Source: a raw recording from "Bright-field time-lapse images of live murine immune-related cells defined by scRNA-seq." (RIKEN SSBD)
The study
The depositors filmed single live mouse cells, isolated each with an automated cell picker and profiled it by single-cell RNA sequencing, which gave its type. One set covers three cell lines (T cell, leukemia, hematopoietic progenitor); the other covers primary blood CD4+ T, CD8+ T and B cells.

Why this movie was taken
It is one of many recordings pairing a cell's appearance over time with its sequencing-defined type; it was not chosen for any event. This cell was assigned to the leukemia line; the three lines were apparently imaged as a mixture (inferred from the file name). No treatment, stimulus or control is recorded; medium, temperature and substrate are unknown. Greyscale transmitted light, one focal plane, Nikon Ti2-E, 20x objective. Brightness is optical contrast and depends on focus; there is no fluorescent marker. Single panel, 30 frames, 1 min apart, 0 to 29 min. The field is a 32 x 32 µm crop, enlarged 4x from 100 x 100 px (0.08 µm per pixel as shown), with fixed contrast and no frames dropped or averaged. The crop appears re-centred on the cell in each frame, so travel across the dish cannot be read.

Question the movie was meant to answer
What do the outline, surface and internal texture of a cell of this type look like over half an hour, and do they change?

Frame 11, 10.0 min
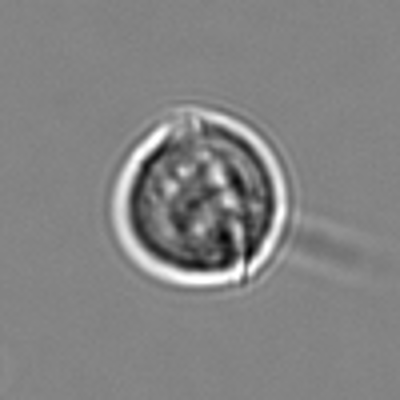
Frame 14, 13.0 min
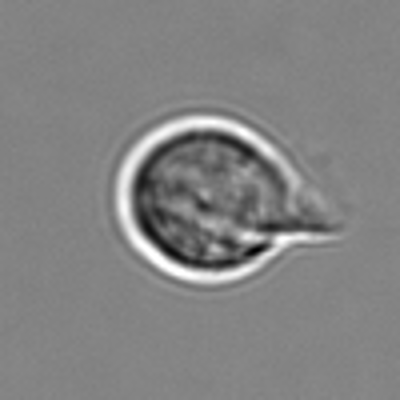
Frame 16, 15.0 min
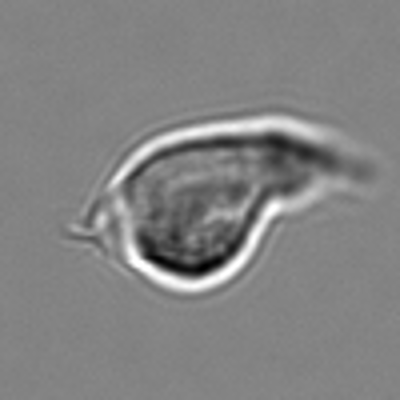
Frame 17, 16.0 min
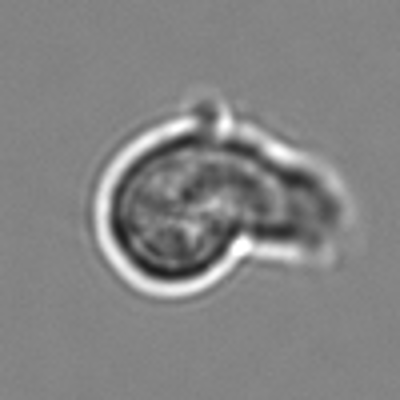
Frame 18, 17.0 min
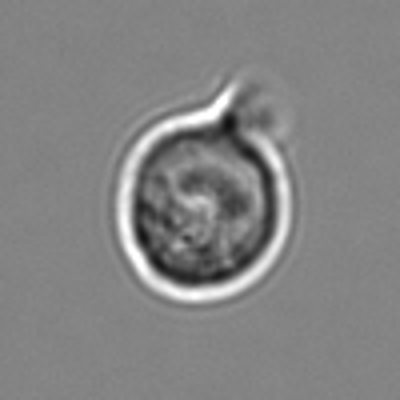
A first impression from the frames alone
A ridge or crease spans the rounded cell and ends in paired knots at opposite rims. Seen: whenever the broad front is absent, a refractile band or pair of lines often crosses the body. At 12 and 27 min it joins a projection to a small bright knot that notches nearly the opposite rim, and at 14 min a crease on one side faces a knot on the other. At 25 min three rim sites are marked, and a dark chord joins two of them inside the bright outline. Inference: the knots may be edge views of one continuous ridge running partly round the cell, formed when a free-standing actin sheet collapses onto the tense body. That would make separate-looking tufts and spikes parts of one structure. A cortical contractile groove, or a fibre lying over the cell, could look similar in one focal plane. Free-standing sheets are known in HL-60 cells, but a collapsed sheet girdling a leukemia cell is not explained by the background.

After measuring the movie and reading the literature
A thin membrane sheet, probably seen edge-on
In 5 of 30 frames of one restless mouse leukemia cell, a bright line about one micrometre wide crosses the rounded cell and appears to join marks on distant edges, probably a thin membrane sheet of a kind known in other white blood cells, although the full connection passed a strict test in only two frames.

Limits first. Whether the line is membrane or actin, lies on one face or runs round the cell, or is a collapsed sheet, cannot be tested in unlabelled single-plane images taken once a minute. Where the joining of opposite rim marks could be tested, support was partial.

This leukemia cell alternates between a compact body and broad ruffled fronts. In 5 of 30 frames (10, 11, 12, 25, 27 min) I see a bright band with dark flanks crossing the body to a spike or knot. An arc test between automatically found rim knots first favoured all five. Corrected for several pairs per frame, 3 of 5 pass, with 11 and 25 min just missing (p=0.061, 0.073); demanding a consistent line along the full span, 2 of 5 pass. One frame without a convincing band also passes, so the test gives false hits. At 14 min nothing joins crease and knot, and at 25 min the reader's chord follows the dark rim. Of 11 compact frames, at most 5 have a band.

By eye the bands recur in 1 of 5 other movies, the last two frames of plate2_53, another ruffling leukemia cell; one of those frames passes the corrected test and neither passes over the full span. The T cell and progenitor gave 0 of 25 and 0 of 9 frames, but artificial bands near the weakest real contrast were recovered in only 11 of 18 control frames. So a link with ruffling is suggested by two cells, and nothing follows about leukemia cells as a group.

A surface sheet or low ridge seen edge-on fits best, at about 60%. The band is 1.0-1.4 um wide, near the width of the cell's own outline, so thickness is unresolved. The nearest paper opened, PMC5614560, shows HL-60 sheets starting as linear ridges and meeting in T and Y junctions. Folding ruffles that unfurl again are known in RPE1 cells (PMC8042924). The outline is larger both before and after each ridge episode, so birth, collapse and an intact sheet turned edge-on cannot be told apart.

Could the data have produced it? Re-centring cannot draw a line. Enlargement from 0.32 um pixels limits the width. No averaging was recorded. A single bright-field plane superimposes faces, so it could make separate structures look joined; focus may affect visibility (p=0.047). A contractile groove or aligned filopodia remain possible.

The record does not mention the feature; no paper was found. What remains new is a label-free example in one cell, with a weak second. The girdle stays a conjecture for fast membrane volumes to decide.

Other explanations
1. Independent filopodia or tufts with separate lines on upper and lower faces that only look joined in one focal plane: about 15%. For: full-span test passes in 2 of 5 frames; knots without a joining band at 15, 16, 25. Against: frames 11 and 28.
2. Cortical contractile groove or fold: about 12%. For: rim notch, smaller outline in ridge frames (median 169 vs 192 um2, p=0.030, a check, frames chosen by eye). Against: in 12, 13, 28 the band continues into a projection. Myosin untested. A division furrow is unlikely: no progressive constriction.
3. Internal structure such as a nuclear cleft: about 7%. Against: lines reach and pass the outline.
4. Adhering fibre or debris: about 3%. For: a blurred strand outside the cell at 8-10 min. Against: it does not line up with the band at 10 min, and orientation changes.
5. Optical or focus effect alone: about 3%. For: outline width differs (p=0.047). Against: fringes would not end in spikes.

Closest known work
PMC5614560 (opened in passages), nearest: HL-60 cells by lattice light sheet. Same: free-standing thin sheets, linear ridges across the membrane, rosettes with T/Y junctions, hard to recognise in 2D projections; similar sheets noted in Jurkat and dendritic cells and monocytes. Differs: labelled 3D imaging of crawling cells; ridges are the start of sheets. Left as new: only that similar lines are visible in label-free bright field in one mouse leukemia cell (a second more weakly), with ends near opposite rims; the girdle is a conjecture.
PMC8042924 (opened in passages): RPE1 cells; ruffles (0.83 um thick) collapse into compact folds after Rac1 is switched off and can unfurl again. Same: a collapse step. Differs: adherent epithelial, induced.
PMC5481797 (opened in passages): circular dorsal ruffles that contract and collapse on flat cells; different geometry.
PMC7010256 (abstract opening only): CLL cells polarise spontaneously; no ridge mentioned there.

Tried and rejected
Longest-line score: main frames 11 and 30 highest (2.35, 2.33), but static granular plate15_25 scored 1.9-2.3 throughout, so not specific. Rim knots alone not specific: mean per frame 1.9 main, 2.3 plate2_53, 2.2 plate15_25, 2.9 T cell, 1.6 progenitor, 0 plate1_94. First knot script failed. Uncorrected pair test: plate15_25 gave KS p=0.013 from only 3 pairs, and T cell had 3 of 56 pairs p<0.05 (chance); replaced by the per-frame test, where both gave 0. Extreme arcs were excluded to remove frame 1, but it still passed. Order of ridge and front: no direction. Searches on lymphocyte ridges and swimming leukocytes gave no closer leukocyte paper; the last search was refused.

